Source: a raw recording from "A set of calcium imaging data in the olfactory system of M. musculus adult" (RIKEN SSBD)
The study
Two-photon GCaMP imaging at several stages of the adult mouse olfactory system (sensory neurons, their axon terminals, mitral/tufted cells), comparing activity during nasal airflow and during odors at several dilutions.

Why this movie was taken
It is one of many odor recordings in the collection. A living, tracheotomized mouse expressing GCaMP3 (brighter when calcium rises) is imaged in the olfactory bulb; the signal is inferred to come from mitral/tufted cell dendrites in glomeruli. Odor: propionaldehyde, 1:1000 (from the file name), with artificial sniffing, inferred at one cycle per 0.6 s. Odor times are not recorded; onset near 55 s is only inferred from other sampled trials, and the end is unknown. Both panels show the same 509 x 509 µm field. Left: fluorescence in gray. Right: dF/F against 48-53 s; black no change, red to yellow to white increases, blue to cyan decreases. The 88 frames, 0.429 s apart (3-frame running mean), cover 39.9-77.3 s of an 81 s recording. No motion or bleaching correction; single sniffs are not resolved, and flicker or banding may be aliasing.

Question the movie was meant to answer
Does fluorescence change across this field around the time of odor delivery, and if so where, when and in which direction?

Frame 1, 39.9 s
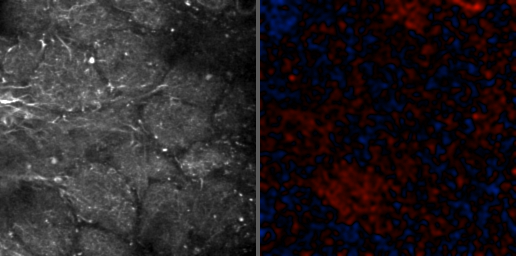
This is the glomerular layer of a living mouse's olfactory bulb. Each glomerulus is a ball of neuropil, here roughly 100 µm across, where axons of sensory neurons sharing one odorant receptor excite the dendritic tufts of mitral and tufted cells. Local periglomerular and short-axon cells shape that input, in part through inhibition. GCaMP3, inferred to be in mitral/tufted cells, picks out the finely textured tufts, while dark seams probably hold unlabelled juxtaglomerular cells and vessels. The bright fibres crossing between glomeruli are probably labelled dendrites or other processes of these cells.

Artificial sniffing draws air through the nose, and in other work airflow alone can drive some sensory neurons mechanically. Propionaldehyde, a small aldehyde, should recruit glomeruli whose receptors bind it, so the test is which ones change their calcium, and whether it rises or falls.

Well before the inferred odor onset, most glomeruli sit near their reference level, with only patchy noise. One glomerulus in the lower part of the field is modestly above its 48–53 s level across most of its neuropil, as are smaller patches at the upper edge. This glomerulus-shaped elevation suggests spontaneous or airflow-driven activity, though slow drift or sniff aliasing could contribute.

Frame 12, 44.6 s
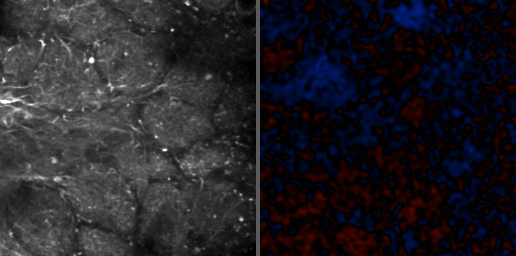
The bulb is still at rest, but its glomeruli are not silent: whole tufts drift weakly above and below their reference level, each on its own schedule. The lower glomerulus that stood out earlier lost its elevation within about a second, which argues against slow drift as its cause. A round glomerulus right of centre then dipped as a unit while its neighbour above was slightly raised. A patch at the upper edge went from above to below reference, and a large glomerulus in the upper left is now low.

Because these changes often follow glomerular outlines, they probably reflect input shared by the mitral/tufted dendrites of each glomerulus, from spontaneous or airflow-driven sensory firing, with the dips perhaps reflecting less excitation or local inhibition. Sniff-locked calcium sampled too slowly could produce the same coming and going, and the weak band along the lower edge may be aliasing. None of these changes is sustained across the field, so they set the background any odor response must exceed.

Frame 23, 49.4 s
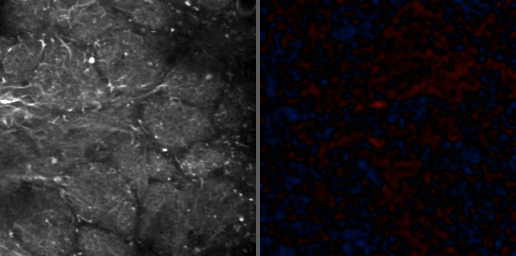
The bulb is still in its resting state, with individual glomeruli moving between slightly low and slightly high calcium. The small upper-edge glomerulus stayed below reference until 46.8 s, then rose above it within about a second and had faded by 49.4 s. The large upper-left glomerulus recovered more gradually, over about three seconds. Two neighbours at the lower left rose together around 47 s and fell back by 48.5 s. These separate time courses fit fluctuating sensory input or local inhibition acting on each glomerulus's mitral/tufted tufts, although sniff aliasing remains possible.

The faint rise at 48.5 s is different: it ignores glomerular borders, so it is more likely a shared brightness fluctuation or aliasing than selective input. The small streaks along fibres at 49.4 s, about 13% up in the clearest one, are more likely dendritic calcium than sideways tissue movement, which is far too small here to produce them.

The present calm is partly built in, because the last frames fall within the 48–53 s reference window. Nothing here resembles an odor response.

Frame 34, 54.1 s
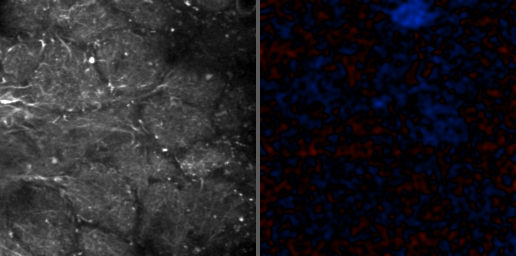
The bulb still shows no odor response, but the small upper-edge glomerulus, which had been near or slightly above reference at 49.4 s, is now in a dip about 17% below reference, as deep as its earlier one around 46 s. Its tufts were weakly low by about 52 s, and the dip deepened through 53.2 to 54.1 s, filling a compact, glomerulus-sized area. Less sensory excitation or local inhibition of its mitral/tufted dendrites could produce this. Because it starts more than two seconds before the inferred onset and repeats an earlier dip of the same size, it is probably ongoing activity, although the onset time is uncertain.

The round glomerulus right of centre behaves differently, rising at 50.2 s, falling by 51.1 s and low again now. A lower-edge glomerulus brightened at 53.2 s and had faded by 54.1 s. Such unsynchronised swings fit glomerulus-specific input, though aliased sniffing could contribute. The faint horizontal band crosses glomerular borders, so it is more likely aliasing than neural activity.

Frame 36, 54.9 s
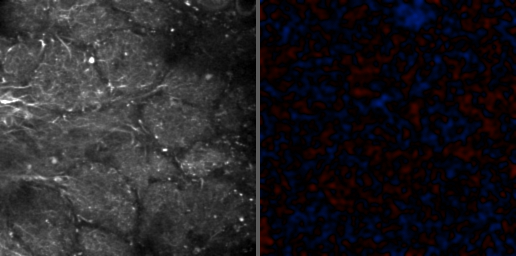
The bulb has reached the inferred onset time without a detectable odor response, and the glomeruli that were low are relaxing back toward reference. The small upper-edge glomerulus regained a little under half of its lost signal by 54.5 s, then stayed about 9% low at 54.9 s. The round glomerulus right of centre also recovered, its dip breaking up into patches. Shrinking dips fit transient inhibition lifting or ongoing sensory excitation returning to these mitral/tufted tufts, and they weaken the idea that the upper-edge dip was the start of an odor-driven suppression.

A small spot beside the fibres crossing mid-field stays about 11% low throughout, probably a local calcium drop in one process, because sideways tissue movement is too small to explain it. The weak rises to the right of the round glomerulus and in the lower left are patchy and no larger than earlier flicker. Propionaldehyde may not yet have reached the epithelium, or calcium may not have risen enough to show; the onset time itself is uncertain.

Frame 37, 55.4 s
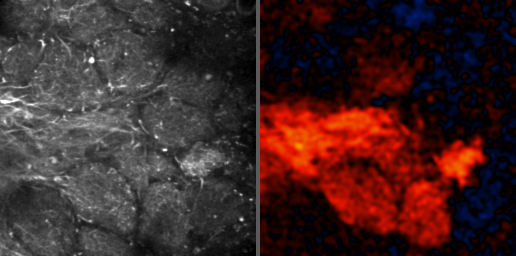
Activity driven by propionaldehyde has very probably reached the bulb: within one frame step, calcium rises together in a subset of glomeruli, far beyond the earlier flicker. The strongest rises, 45–50%, fill the fibre-rich neuropil at mid-left and a compact glomerulus at lower right, whose tufts are now visibly brighter. Two larger glomeruli below rise less, by about 30%, and one above the mid-field fibres only faintly.

Sensory axons carrying receptors that bind this aldehyde are probably releasing glutamate onto these mitral/tufted dendrites, so calcium enters as they depolarise. The rise stops sharply at glomerular borders, and neighbours such as the lower-left glomerulus and the round one right of centre stay near reference, which fits receptor-specific input rather than movement or a shared brightness change. Graded sizes could reflect receptor affinity or how far each glomerulus had responded when the scan passed it, and frame averaging blurs the exact onset.

Part of the glomerulus at the lower right is slightly low beside its active neighbours, possibly from lateral inhibition, but the dip is within flicker size. The upper-edge dip predates this response.

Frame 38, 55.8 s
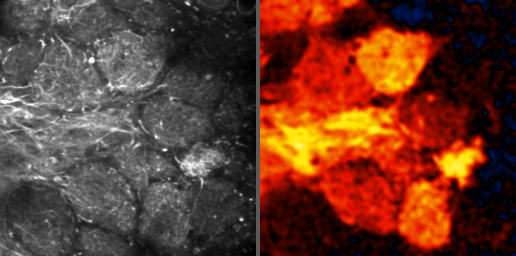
The odor response is spreading and strengthening: mitral/tufted tufts in the upper half of the bulb have now joined it. The large glomerulus above the mid-field fibres, barely raised at 55.4 s, jumps to a strong calcium rise across almost its whole neuropil and visibly brightens. Its left neighbour and patches at the upper left rise less, and the round glomerulus right of centre only weakly.

Receptors with lower affinity might recruit these glomeruli later, or on another sniff, but top-to-bottom scanning could by itself make upper glomeruli appear one frame late. The earlier faint rise in the upper glomerulus therefore reflected timing more than low affinity.

The mid-left neuropil and compact glomerulus keep climbing, while the larger lower glomerulus has nearly levelled off, suggesting glomerulus-specific drive or inhibition. The lower-right dip has largely gone, weakening the lateral-inhibition idea. The small upper-edge glomerulus stays low, perhaps inhibited, but its dip predates the odor response.

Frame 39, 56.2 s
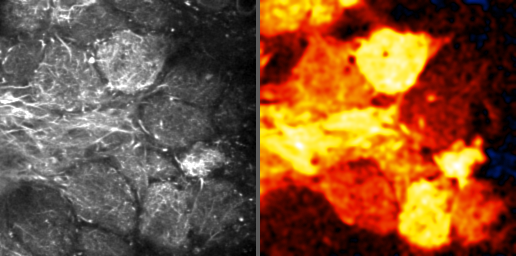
The bulb is still building its odor response, and a new glomerulus joins late. The lower-right one, only about 14% up at 55.8 s, now has calcium raised by about 75% across most of its tufts, and its fine dendrites stand out. Its neighbours at the same scan height rose by 55.4 s, so scan order cannot explain this delay of roughly one frame, somewhat under a sniff cycle. Its receptors may have lower affinity and need more odor to accumulate, or early local inhibition may have held its mitral/tufted dendrites back; the earlier dip in part of it was too small to decide.

The upper glomerulus, the mid-left neuropil, the compact glomerulus and the one below it all climb further, so excitation is still outpacing calcium clearance there, helped by GCaMP3's slow kinetics. The larger lower glomerulus gains little, and the lower-left one rises only about 12%, so selectivity persists. The small upper-edge glomerulus has returned to reference, which weakens the case for odor-driven suppression there.

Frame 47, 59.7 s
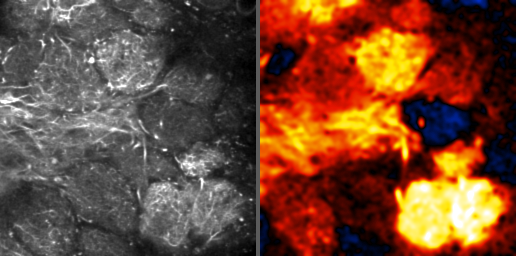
The bulb's odor response is now splitting: some tufts stay excited, some adapt, some join late and one is suppressed. The round glomerulus right of centre, raised by about a quarter until 56.7 s, is below reference by 57.5 s, stays about 10% low and visibly dims. Its earlier dips were brief and excited neighbours surround it, so this is probably odor-driven inhibition. In other work, more excitation among mitral/tufted glomeruli goes with deeper suppression of others (PMC11908152), although reduced sensory input would look the same. A small spot inside stays raised, perhaps a process from another glomerulus.

Two glomeruli are recruited slowly: the one just above the round one reaches about +44% by 58 s, and the small upper-edge one goes from its pre-odor dip to about +40%, so the odor excites rather than suppresses it.

The upper glomerulus loses nearly half of its 56.7 s peak by 59.7 s and the mid-left neuropil about a third, while the larger lower glomerulus almost returns to reference by 59.2 s. Receptor adaptation or growing inhibition could cause this. The lower-right pair peak later, around 57.5 s, more than tripling in brightness, so the late-recruited one was not weakly driven. The lower-left glomerulus slowly rises to about +30%.

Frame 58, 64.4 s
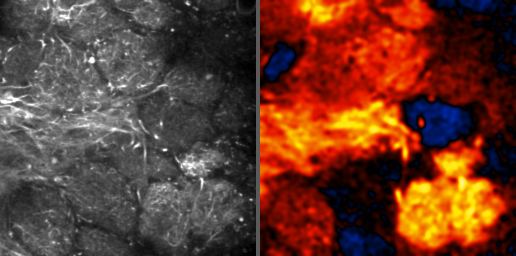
The bulb's odor response is now sorting into glomeruli that adapt and glomeruli that hold. The upper glomerulus loses most of its calcium rise by 63.5 s and dims as a whole, while the mid-left neuropil below it and the compact glomerulus barely change. The lower-right pair adapt too, losing nearly half of their rise since 59.7 s, so at about +100% they now barely exceed the compact glomerulus. The small upper-edge glomerulus instead climbs a little further, to about +50%.

Such unequal change argues against bleaching. A fall over several seconds is also slow for GCaMP3, so the drive itself is probably waning in the adapting tufts, through receptor adaptation, presynaptic inhibition of sensory terminals or synaptic depression. The holding tufts suggest odor is still present, although slow clearance from the mucus could mimic this.

The round glomerulus stays below reference, now for about seven seconds, which strengthens sustained suppression over ongoing fluctuation. A lower-edge glomerulus and a small one at upper left deepen modestly too, while the larger lower glomerulus reaches reference with slightly low patches. This could be widening lateral inhibition, though slow drift could contribute to these weak dips.

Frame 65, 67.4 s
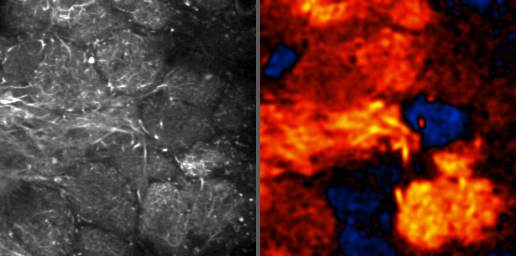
Odor excitation in the mid-left neuropil and the compact glomerulus, which had held until about 66.6 s, now falls together: by 67.4 s the mid-left has lost about a third of its rise and the compact glomerulus about a quarter. Weakening excitation there could reflect adaptation or the start of odor removal, but the upper glomerulus shows no matching drop, and one brief step could be sniff aliasing. The lower-right pair lose calcium more gradually, the right member faster than the left. The persistent rises give no clear sign of odor offset yet.

The larger lower glomerulus has spent its excitation. Its tufts have hovered within a few percent of reference since about 64 s, with low patches at 65.3 s and again at 67.4 s, when the low area follows its outline. The dip is still within pre-odor flicker, so inhibition or adapted sensory axons delivering less than their resting drive is only a possibility. The round glomerulus remains low after about ten seconds, so its suppression outlasts the initial burst.

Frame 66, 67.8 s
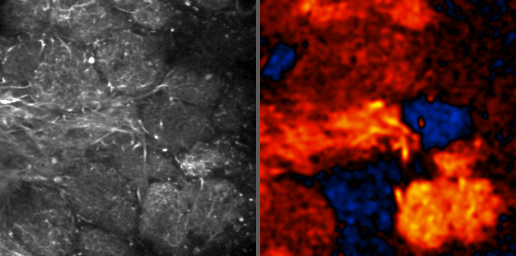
Excitation is now falling in several of the odor-driven glomeruli at once. The upper glomerulus loses much of its remaining calcium rise within one frame step, the upper-left patches weaken, and the mid-left neuropil continues the decline it began by 67.4 s. The upper glomerulus therefore does show a drop, one frame after the mid-left neuropil, which weakens my earlier argument against odor removal. The upper tufts also lagged by one frame at odor onset, so scan order could again explain the delay.

A shared loss of sensory drive, probably as odor begins to leave, would fit, but a sniff-phase dip could look the same. The lower-right pair barely changes, perhaps because its receptors are still occupied or its mitral/tufted activity outlasts the input. The larger lower glomerulus sinks below reference across more of its tufts, and the round one stays suppressed, so inhibition or reduced resting drive has not lifted there.

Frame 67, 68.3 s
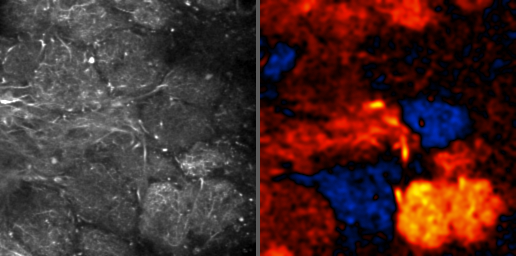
The bulb is losing its odor-driven excitation glomerulus by glomerulus. The upper glomerulus falls close to reference, with small patches now below it. The mid-left neuropil drops again and the compact glomerulus weakens too, while the lower-right pair holds or edges up. The decline has now continued across three frames, which favours falling sensory drive, probably from odor leaving, over a single sniff-phase dip. The 3-frame averaging would stretch one abrupt drop into such a ramp, so its true speed is hidden.

At the edge of the mid-left area, fine neuropil fades while an upper spot and a fibre running down toward the lower-right pair stay high. Thicker dendrites may clear calcium more slowly, or these processes may belong to cells of still-active glomeruli.

A patch cut by the upper edge of the field, near its far corner, does the reverse: about 10–20% low while odor excitation was strong, it has swung to about 25% above reference within three frames. This looks like rebound after inhibition or an odor-offset response, though its baseline is dim. The round glomerulus and the larger lower one instead remain suppressed, so inhibition or reduced resting drive persists there.

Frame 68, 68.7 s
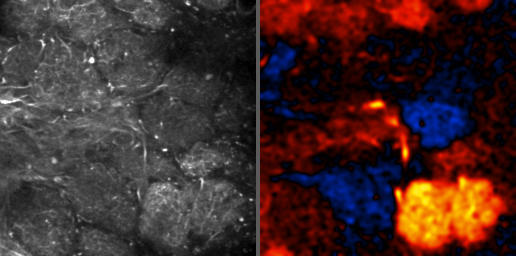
The mid-left neuropil and the glomeruli above it keep losing their odor-driven excitation. The upper glomerulus and its left neighbour now sit around reference, with low patches, and fine tufts along the mid-left fade again. This decline has lasted more than a second, longer than 3-frame averaging would stretch one abrupt drop, so slow odor clearance or GCaMP3's own decay probably adds to it.

The lower-right pair does the opposite: over the last two frames its rise has grown by about 20 points in each member. Residual odor alone would not predict this. Release from lateral inhibition as their neighbours fall silent, or an off-response, would; in other work some juxtaglomerular neurons fire at odor offset (PMC3578271). The patch at the far upper edge rises further too, to nearly 40% above reference.

The upper fibre spot and the fibre descending toward the pair hold steady, while the spots between and inside the round glomerulus fade with the mid-left neuropil. The steady ones are therefore probably processes of other, still-active cells; sideways tissue movement is too small to produce them. The round and larger lower glomeruli stay suppressed, without rebound. Weak lows above the round one and beside the small upper-left one are still near flicker size.

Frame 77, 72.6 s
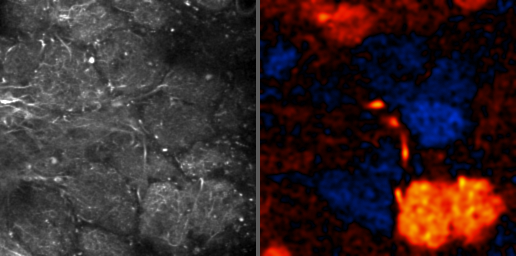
Most of the bulb has now lost its odor-driven excitation. The mid-left neuropil and compact glomerulus fade nearly to reference by about 70 s, and the upper glomerulus slips to or just below it. Falling sensory drive as odor clears is the likeliest cause.

The lower-right pair instead climbs to a second peak, a little over 100% above reference, around 70 s, then weakens visibly between 71.7 and 72.6 s. Its mitral/tufted tufts remain the most active, so release from neighbours' inhibition or recurrent excitation could sustain them after the odor drive falls. A small upper-edge glomerulus also loses most of its rise over those last steps while its left neighbour stays raised. The mid-left, lower-left and small upper-left glomeruli do not drop then, so this is unlikely to be shared brightness, though sniff aliasing remains possible. The larger lower glomerulus nearly escapes suppression at 71.7 s but is slightly lower again at 72.6 s.

The round glomerulus stays suppressed, without rebound, whereas the patch at the far upper edge remains about 30% above reference. The lower part of the curved fibre path rises and falls with the pair, which favours processes of that pair's cells; the uppermost spot keeps its own, slower course and probably belongs to another cell.

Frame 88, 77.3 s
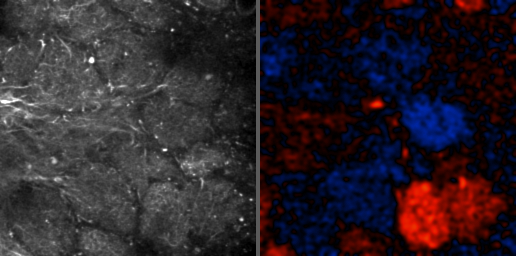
The last strongly excited glomeruli, the lower-right pair, are now losing their drive, and they part ways. Both members decline nearly together until about 73 s. The right one then falls faster and is clearly weaker by 77.3 s, about 24% above reference against 40%. The right member is the late-recruited glomerulus, and being last on and first off of the pair suggests its receptors need more odor, so high affinity is unlikely to explain its long response. Stronger inhibition of its mitral/tufted tufts could also explain this.

The fibre segments nearest the pair fade alongside it, supporting them as processes of its cells. The uppermost spot even brightens briefly near 75–76 s while the pair falls, so it probably belongs to a different cell. The upper-edge glomerulus fades to reference, but the patch at the far upper edge is still about 25% raised.

The round glomerulus stays suppressed about 20 s after its dip began, without rebound, so either inhibition outlasts most excitation or its resting drive remains low. The larger lower glomerulus reaches reference by about 76.5 s, then dips at 77.3 s with the upper glomerulus and the pair, while the lower-edge and compact glomeruli rise slightly, so that last step is glomerulus-specific flicker or aliasing rather than a shared brightness change.

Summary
Each glomerulus gathers sensory axons that share one odorant receptor and passes their input to mitral/tufted dendrites, while local interneurons shape it. From 39.9 to 54.9 s, glomeruli wavered weakly and independently around reference, probably reflecting spontaneous or airflow-driven input, with some sniff aliasing. At 55.4 s calcium rose abruptly in the mid-left neuropil, the compact glomerulus and two larger lower ones, one of them the left member of the lower-right pair. The upper glomerulus followed at 55.8 s, probably because of scan order, and the right member of the pair mainly at 56.2 s. The small upper-edge glomerulus and the one above the round glomerulus were recruited more slowly. The upper glomerulus peaked near 56.7 s and the pair near 57.5 s. The round glomerulus was suppressed from about 57.5 s to the end. A larger lower glomerulus returned to reference by about 64 s and was clearly below it from about 67.8 s. Excitation waned unevenly: the upper glomerulus and the pair adapted, while the mid-left neuropil and compact glomerulus held. These last two fell from about 67 s, joined by the upper glomerulus from 67.8 s, probably as odor cleared, and were near reference by about 70 s. Meanwhile the pair rose again to a second peak near 70 s, and a patch at the far upper edge swung from suppression to a lasting rise. The pair then faded and was still raised at 77.3 s.

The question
Yes. Fluorescence changes strongly and selectively from 55.4 s, close to the inferred onset. Increases dominate: at 59.7 s they fill the upper glomerulus, mid-left neuropil, compact glomerulus, upper-left patches and, most strongly, the lower-right pair. Decreases are fewer: the round glomerulus and, more weakly, a small upper-left one, the far upper-edge patch during the response, and the larger lower one late. The frames at 39.9 and 54.9 s show only weak background changes.

The movie answers where, when and in which direction clearly. Two repeat trials of the same field show nearly the same map, onset within about a frame and the same collapse near 67–68 s, so the changes are locked to stimulus delivery and not to chance activity. They are still only partly tied to propionaldehyde itself, because odor times are unrecorded and no blank was compared.

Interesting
1. The round glomerulus dims for about 20 s among excited neighbours, and the larger lower one switches from excitation to weak suppression; both recur in the repeats. This could be interneuron inhibition or loss of resting, perhaps airflow-driven, input. I am confident of the decreases, less of the cause. Imaging sensory terminals, blocking GABA receptors locally and stopping airflow would separate these.

2. When most excitation collapses, the lower-right pair rises again and the far upper-edge patch rebounds. Release from lateral inhibition or odor-offset firing could do this. The patch's reversal recurs in both repeats, but its baseline is dim; the pair's second rise is clear in one repeat and weak in the other. Recorded valve times and local GABA block would test it.

3. The right member of that pair joins about 0.4 s after its neighbours at the same scan height, yet becomes one of the strongest. Slow odor accumulation at its receptors or early inhibition could delay it. The delay recurs in both repeats. Faster imaging across dilutions, with terminals recorded too, would test it.

4. Fibres curving toward that pair outlast the mid-left neuropil. The lower segments follow the pair and may be its cells' dendrites or axons, but the uppermost spot rises and falls far more slowly and is probably another cell's. Sideways movement is too small to explain them; sparse labelling and tracing would test it.

